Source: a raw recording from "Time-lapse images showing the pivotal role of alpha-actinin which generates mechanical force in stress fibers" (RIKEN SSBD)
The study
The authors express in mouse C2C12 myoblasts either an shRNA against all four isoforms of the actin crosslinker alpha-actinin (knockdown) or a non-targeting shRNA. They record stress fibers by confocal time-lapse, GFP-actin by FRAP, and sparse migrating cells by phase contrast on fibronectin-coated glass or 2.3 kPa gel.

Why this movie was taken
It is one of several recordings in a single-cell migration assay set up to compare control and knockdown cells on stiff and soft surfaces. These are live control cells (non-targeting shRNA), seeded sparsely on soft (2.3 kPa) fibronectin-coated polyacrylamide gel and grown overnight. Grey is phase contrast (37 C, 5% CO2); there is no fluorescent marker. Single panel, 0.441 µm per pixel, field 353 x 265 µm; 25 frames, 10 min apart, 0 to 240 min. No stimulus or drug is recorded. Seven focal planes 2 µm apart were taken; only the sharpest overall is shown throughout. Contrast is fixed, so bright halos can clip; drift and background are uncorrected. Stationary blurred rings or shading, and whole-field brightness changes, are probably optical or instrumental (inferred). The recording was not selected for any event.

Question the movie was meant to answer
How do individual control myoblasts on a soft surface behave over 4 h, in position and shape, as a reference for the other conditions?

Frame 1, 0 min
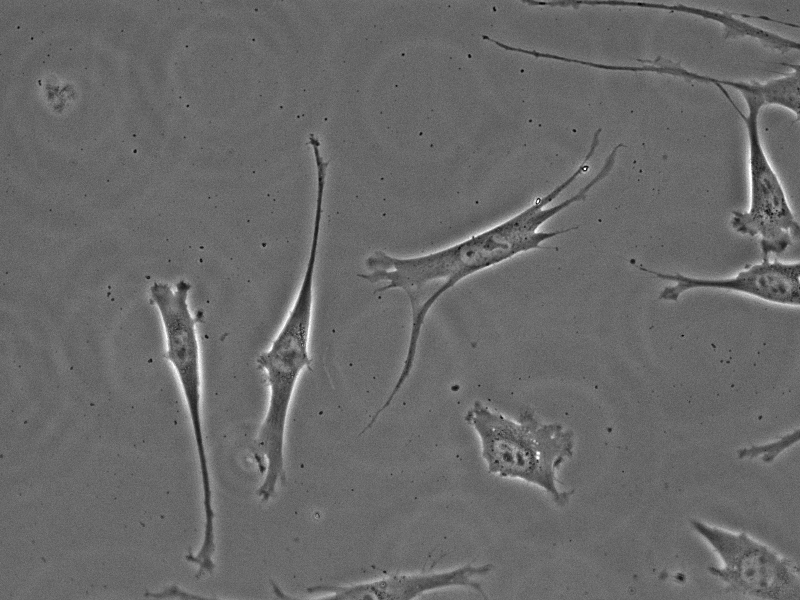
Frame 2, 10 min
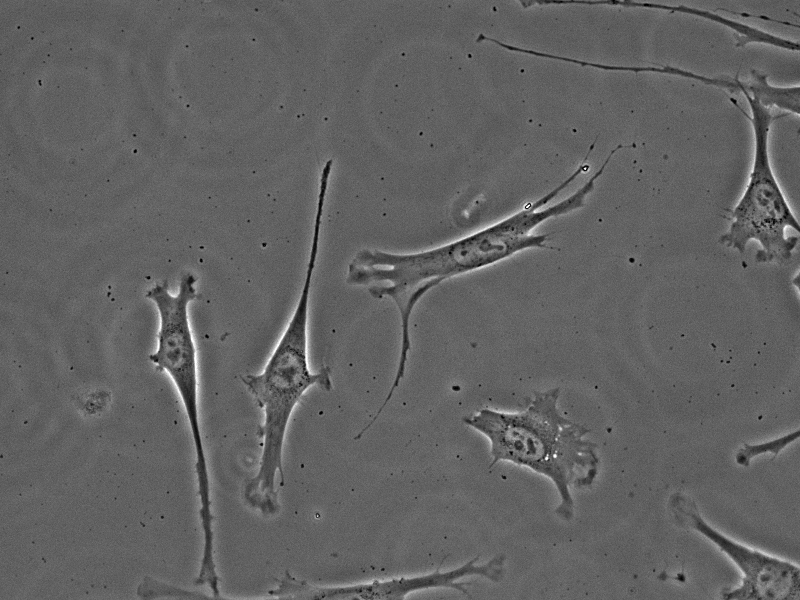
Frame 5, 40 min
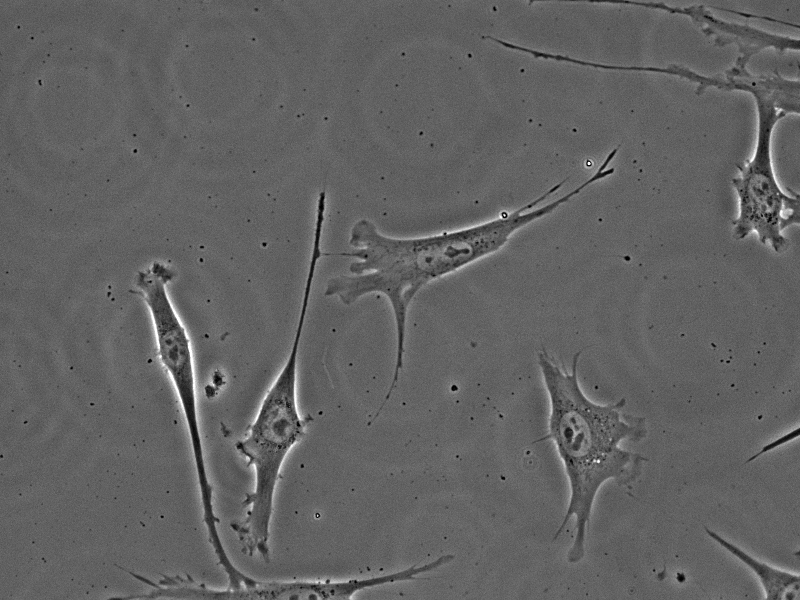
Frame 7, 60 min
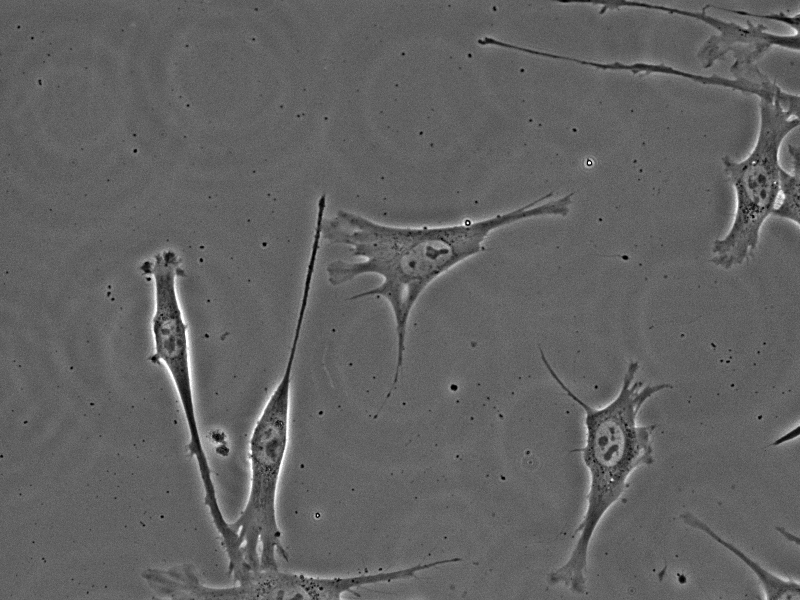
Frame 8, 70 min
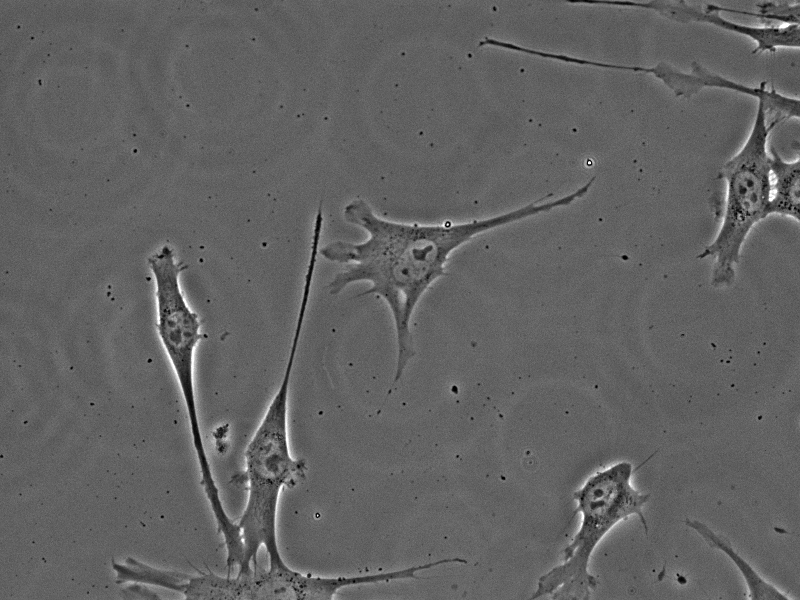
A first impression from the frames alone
A particle rides on the central cell's edge with speed and direction different from the nucleus, giving an unplanned tracer of cortical flow. The ring starts on the long arm and moves about 48 µm toward the left front by 80 min, while the nucleus moves about 34 µm. It then drifts back by about 8-9 µm until about 150 min, while the nucleus barely moves sideways. It moves about 45-50 µm forward again by 240 min. It therefore stays with the cell but shifts relative to the nucleus. A similar ring at the arm tip stays on the gel although the arm passes it repeatedly. In other cells, surface-bound beads follow cortical flow. The backward drift during split polarity may report flow reversing as rival arms compete. Distances are estimated from the contact sheets.

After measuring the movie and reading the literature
A cell-borne particle shifts around a turning nucleus
On one crawling muscle-precursor cell, a speck stuck to the cell's edge was carried forward faster than the nucleus, slipped back about 8 micrometres, then was carried forward again until level with the nucleus; this shows that the cell's flank and nucleus moved by different amounts, but whether the cell's cortex was flowing was not tested.

Cortical flow, the point of the first reader's interpretation, cannot be tested here: there is no actin marker, no known particle coating and only one focal plane. The role of competing arms was not measured. What follows is one particle on one cell.

The central cell crawls left in two runs with a pause between. A ring about 3 µm across sits on its upper flank in 25 of 25 frames, through downward and upward shifts of that edge; field drift is 0.11 µm at most. It is therefore carried by the cell.

The motion is real. From 10 to 80 min the ring went 42.6 µm left and the nucleus 32.0. Over the next 70 min the ring went back 8.9 µm in x and the nucleus 1.3. In the last 60 min the ring moved 49.7 µm and the nucleus 30.2, ending level with it. Early on, frames 2-4, the ring lagged instead, and step by step much of its motion is shared with the nucleus (r=0.72). The 'fixed' ring on the gel moved about 2.8 µm in the first 40 min as the arm left it.

One granule on the same flank shared the reversal (+8.4 µm, ring +7.3, nucleus +0.9), so a stretch of flank went back, not one particle alone. In frames 6-10 markers nearer the rear moved faster, as in a shortening flank; in frames 3-6 the order was opposite or the flank lengthened. The ring may also have overtaken the granule ahead, unless a rear granule reappeared. I favour bulk flank translation and strain (inferred, 58%); flow proper and coupled turning are about 16% each.

The nucleus also turned about 200° anticlockwise, mostly in the two runs. Offset and angle track in level (r=-0.91) but not significantly in steps (r=-0.17, shift p=0.29; about -0.40 by hand without the faulty frame 1). This is a lead only.

Could display or sampling make it? The movie keeps one plane of seven, fixed for all frames, every 10 min. Ring core and rim clip, which blurs the centre by perhaps a pixel, not 8 µm. Projection hides movement over the curved flank, and 10 min steps could hide a brief detachment. The nucleolar midpoint is not the nuclear centre and could bias offsets while the nucleus turns; in the reversal it hardly turned, so that part is safer.

Nearest opened paper: PMC11142150, forward bulk transport in crawling cells and axons. Classic lamellipodial beads go rearward (PMC5299216), and beads may ignore flow (PMC12849310). What is left is a single example with a reversal, seen in 0 of 5 other movies sampled. The original paper was not accessible.

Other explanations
(1) Cortical actin flow sliding relative to the cell body. For: offset from nucleus changes, two edge markers share the reversal. Against: no actin marker; transport is forward, not the classic rearward bead motion; bulk flank movement is enough. About 16%, untested. 
(2) Coupled turning, the flank shearing round the nucleus. For: offset and nuclear angle correlate in level (r=-0.91). Against: step-wise r=-0.17, circular-shift p=0.29, and the backward drift has no clear reverse turning. That step test includes the bad frame-1 angle; removing it by hand from a check's printed values gives r of about -0.40 (n=23), still short of significance and not re-run with a tool. Inconclusive, about 16%. 
(3) Particle rolling or sliding by itself. For: it changes shape in frames 16-17 and may pass a granule. Against: granule and ring share the reversal. About 8%. 
(4) Floating particle, stage drift or tracking error. Against: stays at the edge for 25 of 25 frames by eye, drift 0.11 µm. About 2%.

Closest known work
Nearest: PMC11142150 (opened), active-fluid model and review of bulk flow: cell-body material moves forward toward a convergence zone in crawling cells, and beads bound outside axons move like internal structures. Same: forward transport of a surface marker. Left as new: one myoblast, with an 8 µm reversal between two forward runs; no new mechanism. 
PMC5299216 (opened): coated beads on 3T3 lamellipodia move rearward with actin. Same: surface particle on a crawling cell; differs: direction, time scale, position, known coating. 
PMC12849310 (opened): Dictyostelium beads show no net displacement despite cortical flow; beads need not report flow. 
PMC6050267 (opened): keratocyte stress fibres roll like a wheel, endocytosed beads suggested body rolling. Same: cell body turns while crawling; differs: axis and cell type. 
PMC10942803 (search result only, a check, not opened): C2C12 anticlockwise chirality; one nucleus here cannot test it.

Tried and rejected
Template tracking of the ring slipped to the halo in frames 1-3 and 23-25; replaced by rim segmentation. The granule right of the ring in frames 17-24 coincides with a static gel speck near x=475, so it was dropped. Step correlation of ring offset with nuclear turning: not significant. Gel relaxation around the gel ring: clean specks move about 1 px, so not a field-wide 3 µm shift. Knockdown-cell debris as a replicate: mostly gel-bound. Searches on nuclear rotation gave no direct match. Not done: full particle search in other movies, arm-length measurement, full nuclear outline.

